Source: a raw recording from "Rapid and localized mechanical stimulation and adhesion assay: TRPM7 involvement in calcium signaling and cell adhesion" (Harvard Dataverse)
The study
The authors briefly vibrate a soft gel beside human umbilical vein endothelial cells (HUVECs) with a glass probe (about 207 Hz) and image calcium. One series varies the gel coating; another compares TRPM7 siRNA with non-targeting siRNA.

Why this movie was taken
It is one of many single-field recordings in the coating series, made to compare cells on fully fibronectin-coated, low-fibronectin and untreated gels. This gel (20 kPa polyacrylamide, 37 C) is untreated: no crosslinker, no fibronectin; no siRNA. Left: DIC. Right: same field, YPet/ECFP ratio of the Cameleon calcium sensor (higher = more calcium), log colours: blue <=1.5, cyan 2.0, green 2.7, yellow 3.7, red >=5. Brightness follows sensor fluorescence; colour in dim areas is unreliable. 40x widefield, about 0.4 µm per pixel (inferred). 15 unevenly spaced frames at 0, 30, 60, 90, 120, 209, 213, 223, 233, 242, 251, 281, 311, 341 and 371 s. The stimulus falls in the gap between frames 5 and 6; the vibration is not filmed and the probe position is not logged. Fluorescence is smoothed and background-subtracted, without bleach or drift correction. The recording was not selected and may be uneventful.

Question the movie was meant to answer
Does calcium in a cell on an uncoated gel change after nearby vibration, and if so when and where?

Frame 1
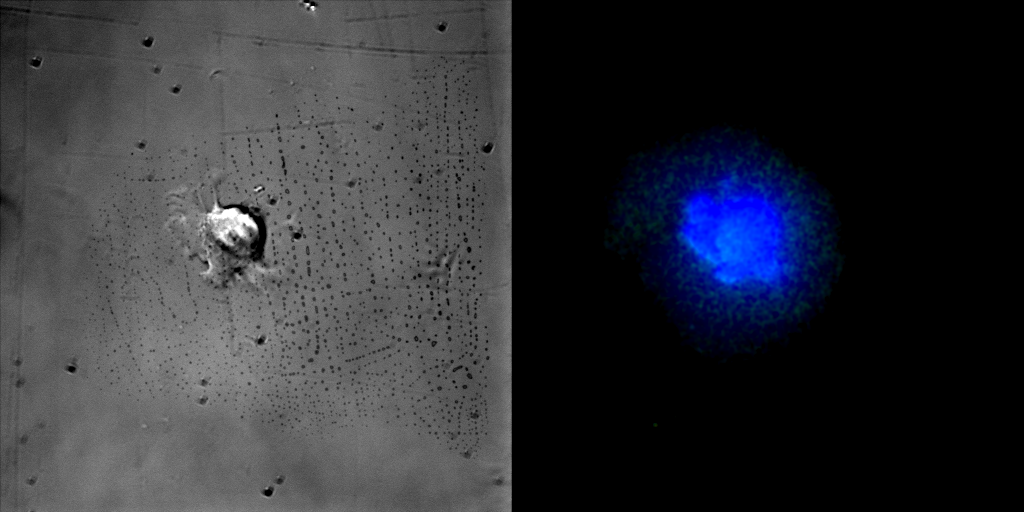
This is a single endothelial cell on a soft gel with no coupled fibronectin, so its integrins have few ligands to grip. HUVECs normally spread flat on matrix, and their actomyosin pulls on the substrate through focal adhesions. In adherent cells, force on these links can open stretch-sensitive cation channels, with TRPM7 a candidate in this study, and can trigger IP3-driven release from the ER. Pumps in the plasma membrane and ER keep resting cytosolic calcium near 100 nM. Cameleon reports a rise when calcium-bound calmodulin folds onto its M13 peptide, increasing FRET from ECFP to YPet. The experiment asks whether vibrating the gel still raises calcium when this mechanical coupling is weak.

Before stimulation, the cell appears to be resting: the ratio is low throughout the body, about 1.5 to 1.7, with no hot spot or wave. It is slightly higher centrally, perhaps over the nucleus or simply where the cell is thickest. In DIC the body is tall and rounded, with only a ragged fringe of thin, ruffled protrusions, consistent with poor adhesion. The fringe suggests some attachment, probably through adsorbed or self-secreted protein. The dim halo is probably out-of-focus light from the thick cell, so its ratio says little about calcium.

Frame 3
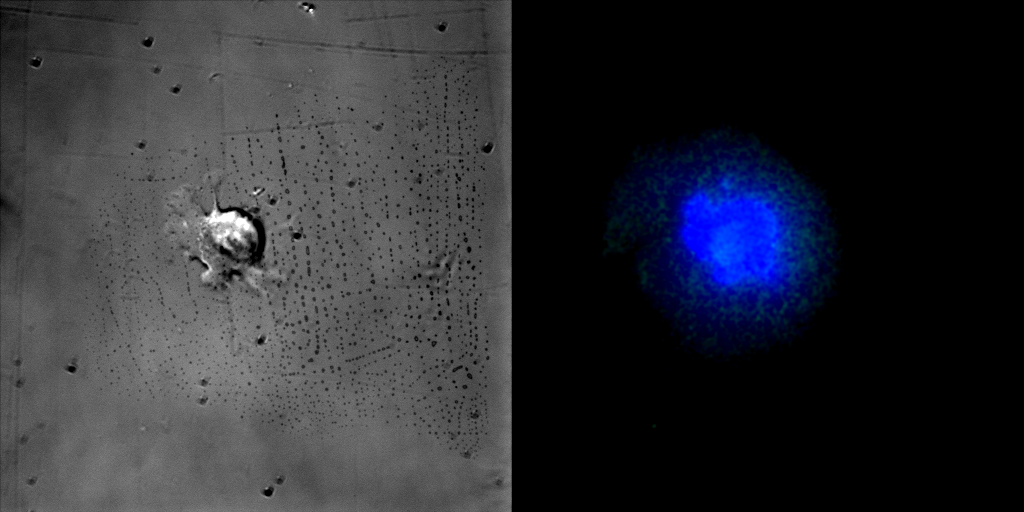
The cell stays at resting calcium while its edge keeps remodelling. The whole-body ratio slips by only about 1%, with no flash or spreading wave in the frames sampled. The parts move in opposite directions: the centre, lower margin and left lobes fall slightly while the upper rim rises. Calcium clearance or bleaching should lower the whole cell together, so a small focus or alignment difference between the two emission images of this tall cell is the likelier cause, and I would not call it a calcium event. Spikes shorter than the roughly 30 s between frames would be missed.

In DIC, the thin ruffles to the upper left and below the body change outline, while marks on the gel only shift together by about 1 µm, so the cell edge itself is moving. Actin polymerisation is probably pushing out membrane that then folds back where integrins find little to hold. The body remains rounded, so this probing has not become spreading. The cell is alive and motile, with a quiet baseline so far.

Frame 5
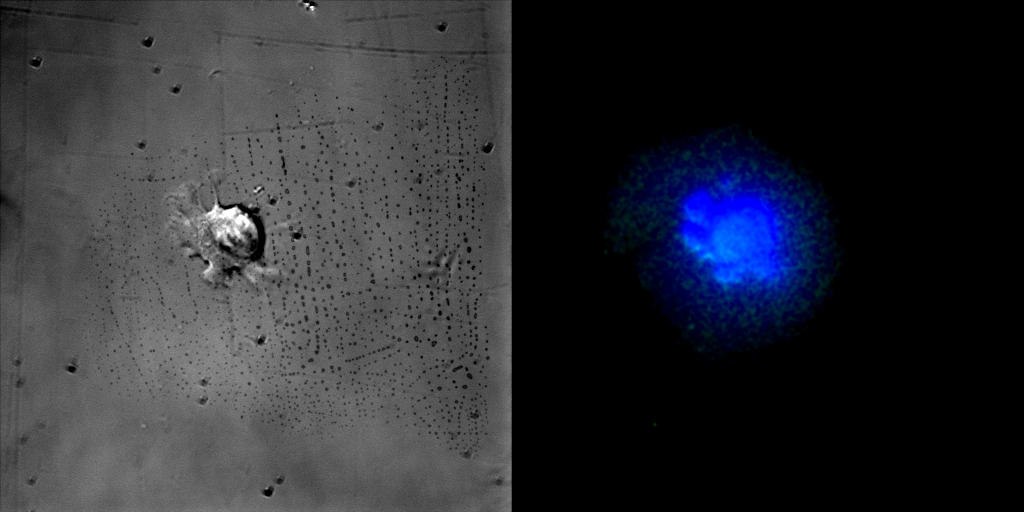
The cell ends the baseline at resting calcium, with no discrete transient. This is the fifth frame, so by the acquisition log it falls at about 120 s, the last view before vibration. The ratio rises by a few percent over the central and lower body, staying below about 1.8, while the upper rim falls by a similar amount, so the whole-cell mean climbs only about 2% from its lowest baseline value. This is the previous pattern in reverse, as expected if focus or alignment between the two emission exposures shifts back and forth. The left lobes also become more sharply banded, with a thin higher-ratio streak at the lower-left edge, which fits the same cause better than a leak or influx. Averaged over the cell, the five baseline frames vary by less than 2% overall.

The upper-left ruffles now look like a broader, ribbed fan, probably from continued actin-driven protrusion, although sharper focus may exaggerate it. The body stays rounded, so adhesion still appears weak. Any response must exceed this small wander.

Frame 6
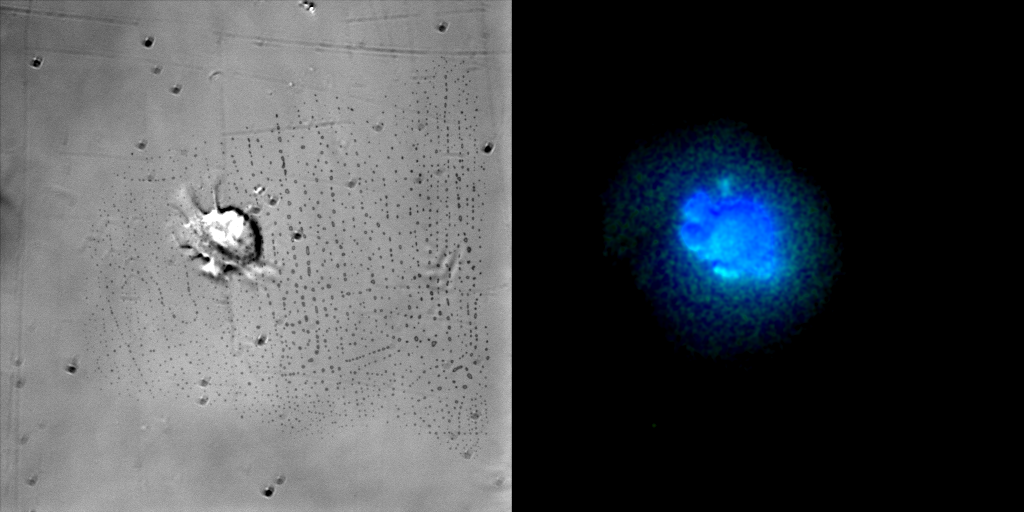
The cell now holds more calcium than at any time in the baseline, in the first view after vibration (sixth frame, about 209 s by the acquisition log). The whole-body ratio has jumped about 10%, from 1.58 to 1.74, while the baseline frames spanned less than 2%. Centre, lower margin, lobes and upper rim rise by similar amounts, with the lower margin reaching about 1.9, so there is no wave front or clear site of origin. Even the dim out-of-focus halo rises in step with the bright body, which argues against a background offset, and a tilt between exposures would not lift every region together. Influx, perhaps with ER release, has probably already spread through the cytosol. An earlier, larger peak could have passed unseen in the roughly 90 s gap. Vibration is the natural candidate, though setting and lifting the probe falls in the same gap. In earlier work with a similar device on fibronectin gels, the same stretch applied by hand gave no response, and changes within 10% were scored as none (PMC3203865), so this rise sits right at that threshold.

In DIC the short ruffles of the upper-left fan have smoothed into a sheet crossed by a few long ribs, and the lower fringe is drawn into thicker folds. Weakly anchored membrane is probably being pulled in, possibly by myosin II, which calcium can activate via calmodulin and MLCK. The sensor-filled body still covers the same area, and the cell remains attached.

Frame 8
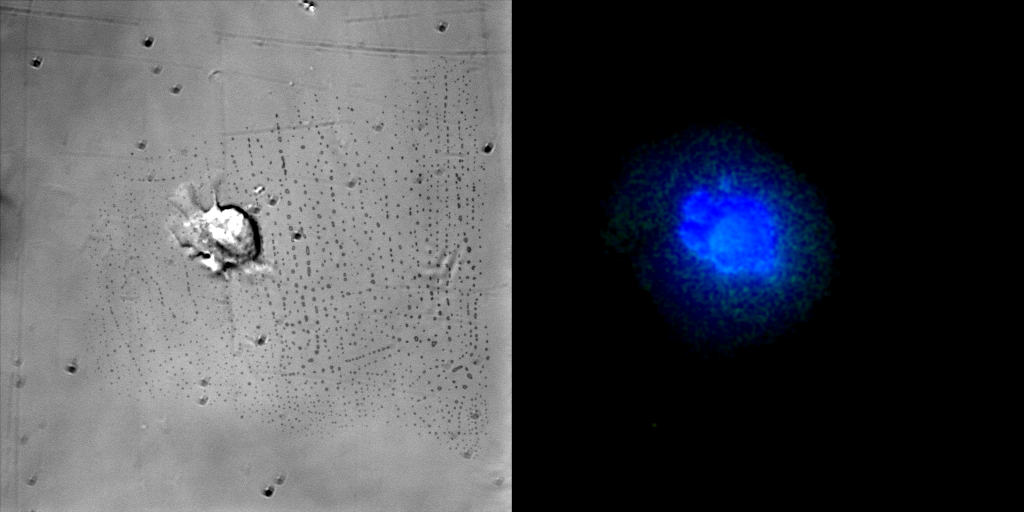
The cell clears most of its calcium rise within 14 s. By the acquisition log the whole-body ratio falls from 1.74 at 209 s to 1.66 at 213 s and 1.61 at 223 s, within about 2% of baseline and with no travelling front. A fast early fall that then slows is what PMCA and SERCA pumps would produce as they empty the cytosol after a brief load. It is much larger and faster than the baseline wander, so focus or movement is a poor explanation. The field stays brighter in DIC than before the gap while the ratio drops, so a light leak does not explain it either. Since clearance is already under way when imaging resumes, the true peak was probably higher and earlier.

The rounded centre remains slightly higher, perhaps over the nucleus. At 213 s the left lobes and lower edge briefly show paired high and low bands, and the upper rim is already near baseline while the lower margin is still high; the bands then even out, which fits cell movement between the two emission exposures better than local calcium release.

The cell also begins to draw in: the sensor-filled area, steady until 209 s, is about 6% smaller by 223 s, and the thick fold at the lower left starts to shrink in DIC. The upper-left fan keeps its ribbed sheet. Calcium-activated MLCK could drive such a contraction, but it may be coincidental.

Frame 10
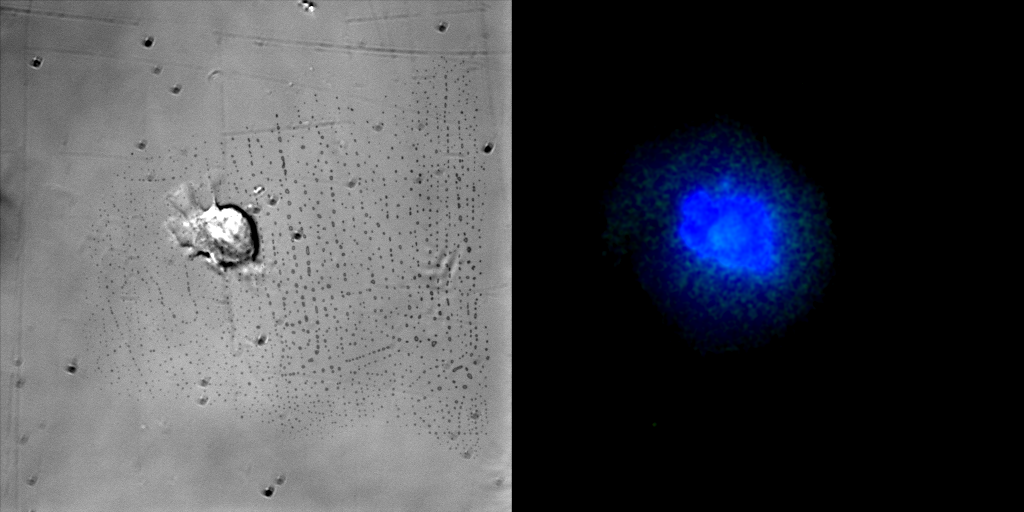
The cell settles back to resting calcium, with no secondary rise. By the acquisition log these frames fall at 223, 233 and 242 s, so a further transient lasting tens of seconds should have been caught here. The ratio slips only about 1% further, to about 1.5-1.6 in most of the body and along the lower margin, while the rounded centre stays a little higher. The steep fall from 209 s has thus flattened onto the baseline, as expected when PMCA and SERCA finish clearing a brief load; steady bleaching or focus drift would not stop there. The clearance time constant is roughly 6 s, so the rise seen at 209 s was a real, short transient, probably caught on its falling side.

The persistent central patch, with no spread from it, fits a thickness or nuclear effect better than local release.

In DIC the upper-left fan keeps its sheet and reaches slightly further out, while the thick fold at the lower left is almost withdrawn into the body. The sensor-filled area shrinks about 3% more. Actin-driven protrusion and actomyosin retraction probably continue on different sides, the retraction outlasting the calcium signal, but the rounded body still shows no real spreading.

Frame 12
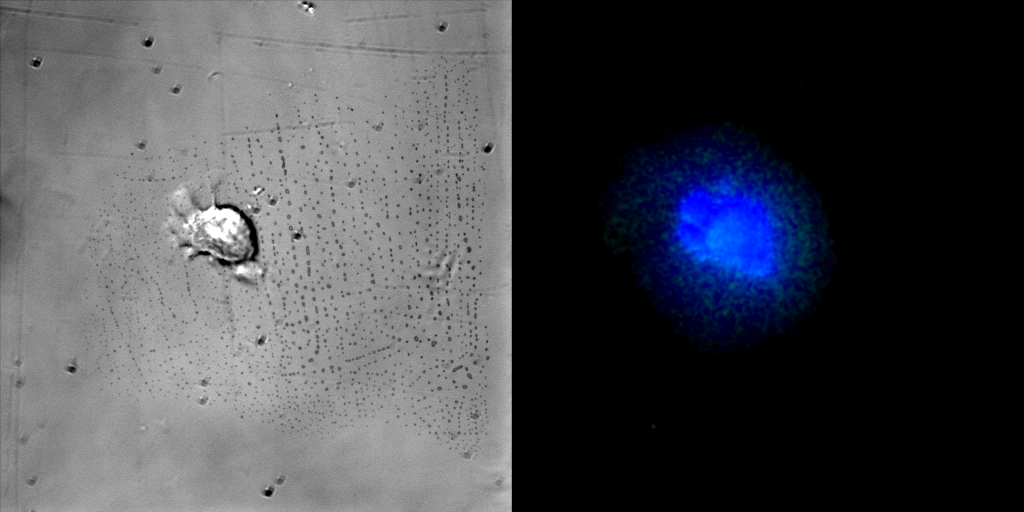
The cell stays at resting calcium while its edge keeps reshaping, so there is still no delayed response. By the acquisition log these frames fall at 242, 251 and 281 s. The ratio remains about 1.5-1.7, with at most a marginal rise in the rounded centre and lower body by 281 s, well within the baseline wander. The central patch neither flashes nor spreads. A faint higher band now separates the left lobes, more likely from a fold or movement between exposures than local release.

In DIC little changes over the first 9 s, but over the next 30 s the fan at the upper left becomes shorter, thicker and more deeply ribbed. The thin fringe below the body gathers into a compact, raised lump, and the body becomes more oval toward it. Weakly held lamella is probably folding back as actomyosin pulls, which needs no global calcium rise: Rho kinase and basal MLCK activity can sustain contraction at resting calcium.

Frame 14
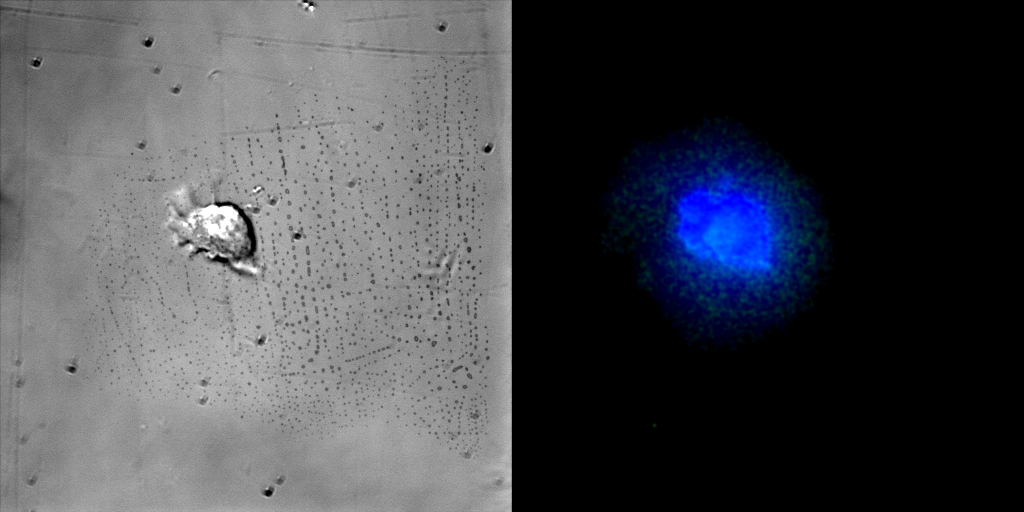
The cell is still at resting calcium while it draws its lower protrusion back toward the body. By the acquisition log these frames fall at 281, 311 and 341 s, the last more than two minutes after imaging resumed, and there is no delayed transient. The ratio stays about 1.5-1.7, with the whole-cell mean changing by less than 1% and the centre and lower body level. The band between the left lobes evens out without spreading, which favours a fold or movement over local release.

In DIC the raised lump below the body stretches along its lower flank by 311 s, still in strong relief, then narrows to a tongue lying against the body by 341 s, and the body tapers toward it. Cortical actomyosin is probably reeling in poorly anchored membrane, perhaps with some cytoplasm moving toward the tongue, since the sensor-filled area also has a sharper lower corner. The upper-left fan changes less and its ribs persist, so a few contacts there may be holding. The cell remains tall and unspread.

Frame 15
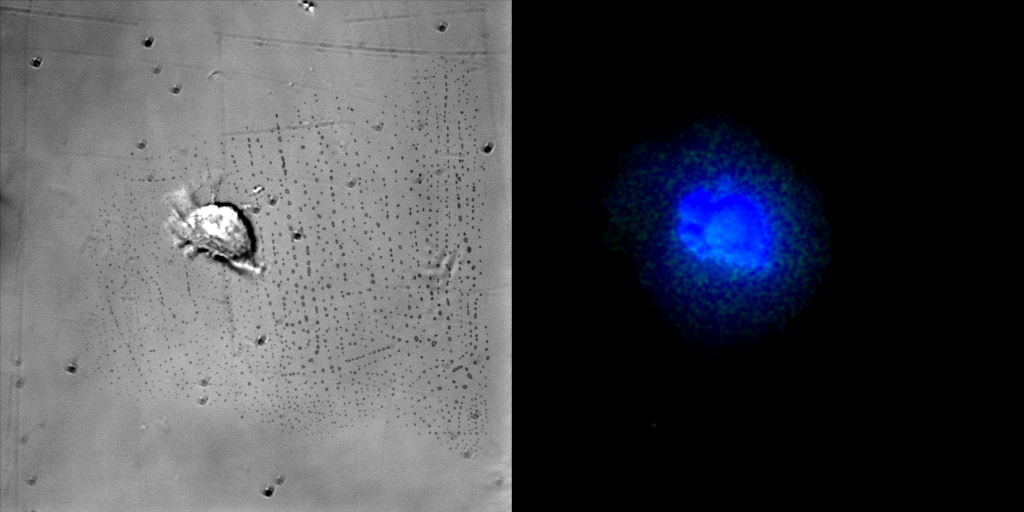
The cell ends the recording at resting calcium, with no late response. The ratio stays about 1.5-1.7 and the whole-cell mean changes by less than 1%; the rounded centre and lower margin remain a little above the upper rim and left lobes. A patch that has held its place this long fits the nucleus or the thickest cytoplasm better than calcium release, which would spread or be pumped away.

In DIC little changes in this last 30 s: the narrow tongue still lies along the lower flank, the ribs of the upper-left fan stand out a little more, and the sensor-filled area is steady. Cortical tension is probably holding the cell rounded, while a few weak contacts hold the ribs.

Overall, the response was a brief, whole-cell rise of about 10% at 209 s, well outside the baseline wander and almost gone by 223 s. It follows the vibration and is probably its falling tail, although the start was not filmed and one cell cannot separate vibration from probe handling or a spontaneous spike. A small signal would fit weak coupling to the uncoated gel, but a larger peak in the gap cannot be excluded.

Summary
A single HUVEC sits on a gel with no coupled fibronectin, so its integrins probably grip only adsorbed or self-secreted protein. Actin pushes thin lamella outward; myosin II and cortical tension probably pull it back where contacts fail. Resting calcium is set by small leaks balanced against PMCA and SERCA pumping, and Cameleon reports the balance.

By the acquisition log, the whole-cell ratio stayed within about 2% (1.56-1.59) during baseline (0-120 s) while ruffles became a ribbed fan at the upper left. At 209 s, after the vibration gap, the whole cell read about 10% higher (1.74). It fell to 1.66 by 213 s and 1.61 by 223 s, a time constant of roughly 6 s, then stayed near 1.6 to 371 s, with no wave or lasting hot spot. The sensor-filled area, steady until 209 s, shrank about 9% by 251 s as the lower-left fold was withdrawn. The remaining fringe gathered into a raised lump by 281 s, stretched along the body by 311 s and narrowed to a tongue by 341-371 s. The body shifted about 5 µm toward the fan, but never spread.

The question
Mostly answered: yes, calcium is briefly and modestly raised in the first view after vibration. The rise is about ten times the baseline scatter, involves the whole cell including the dim halo, and decays as pump clearance would, so focus, thickness or movement explains it poorly. It is already falling when imaging resumes, so its peak, start and site of origin are not seen. Vibration is the likely trigger, but the probe's placement and lifting, or a spontaneous spike, are not excluded. The size is borderline: earlier work with a similar device scored changes within 10% as no response (PMC3203865). Other cells of this series put it in context: two other uncoated cells showed no comparable rise, a third rose about 13% on average with a local hot spot, and one fully fibronectin-coated cell went beyond the top of the ratio scale. That fits weaker coupling on uncoated gel, but so few cells, with unknown probe distance and different gaps, cannot prove it.

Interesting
1. The cell drew in just as its calcium fell, mainly at the lower-left fold, while the upper-left fan persisted. Calcium-activated MLCK could have triggered the contraction, or uneven adhesion may simply have let go; the timing is fairly certain, its cause is not. The shift toward the fan could also be early front-rear polarity. Test: filmed sham and vibrated cells with paxillin and F-actin markers, with or without BAPTA or ML-7.

2. The raised lump at 281 s may be a bleb rather than folded lamella, as I suggested earlier; its narrowing to a tongue within about a minute fits both. Low confidence. Test: fast imaging of membrane and F-actin (a new bleb initially lacks cortex), with blebbistatin or a ROCK inhibitor. Continued retraction at a low calcium ratio would fit Rho kinase-driven contraction.

3. The rounded centre kept a slightly higher ratio throughout and rose and fell with the rest of the cell. It could be the nucleus or simply thick cytoplasm. In HeLa cells nuclear and cytosolic calcium follow each other closely (PMC8467696), so an optical or sensor effect is likelier than truly higher calcium. Moderately sure that it is not release. Test: Hoechst, confocal ratios and a calcium-insensitive Cameleon.

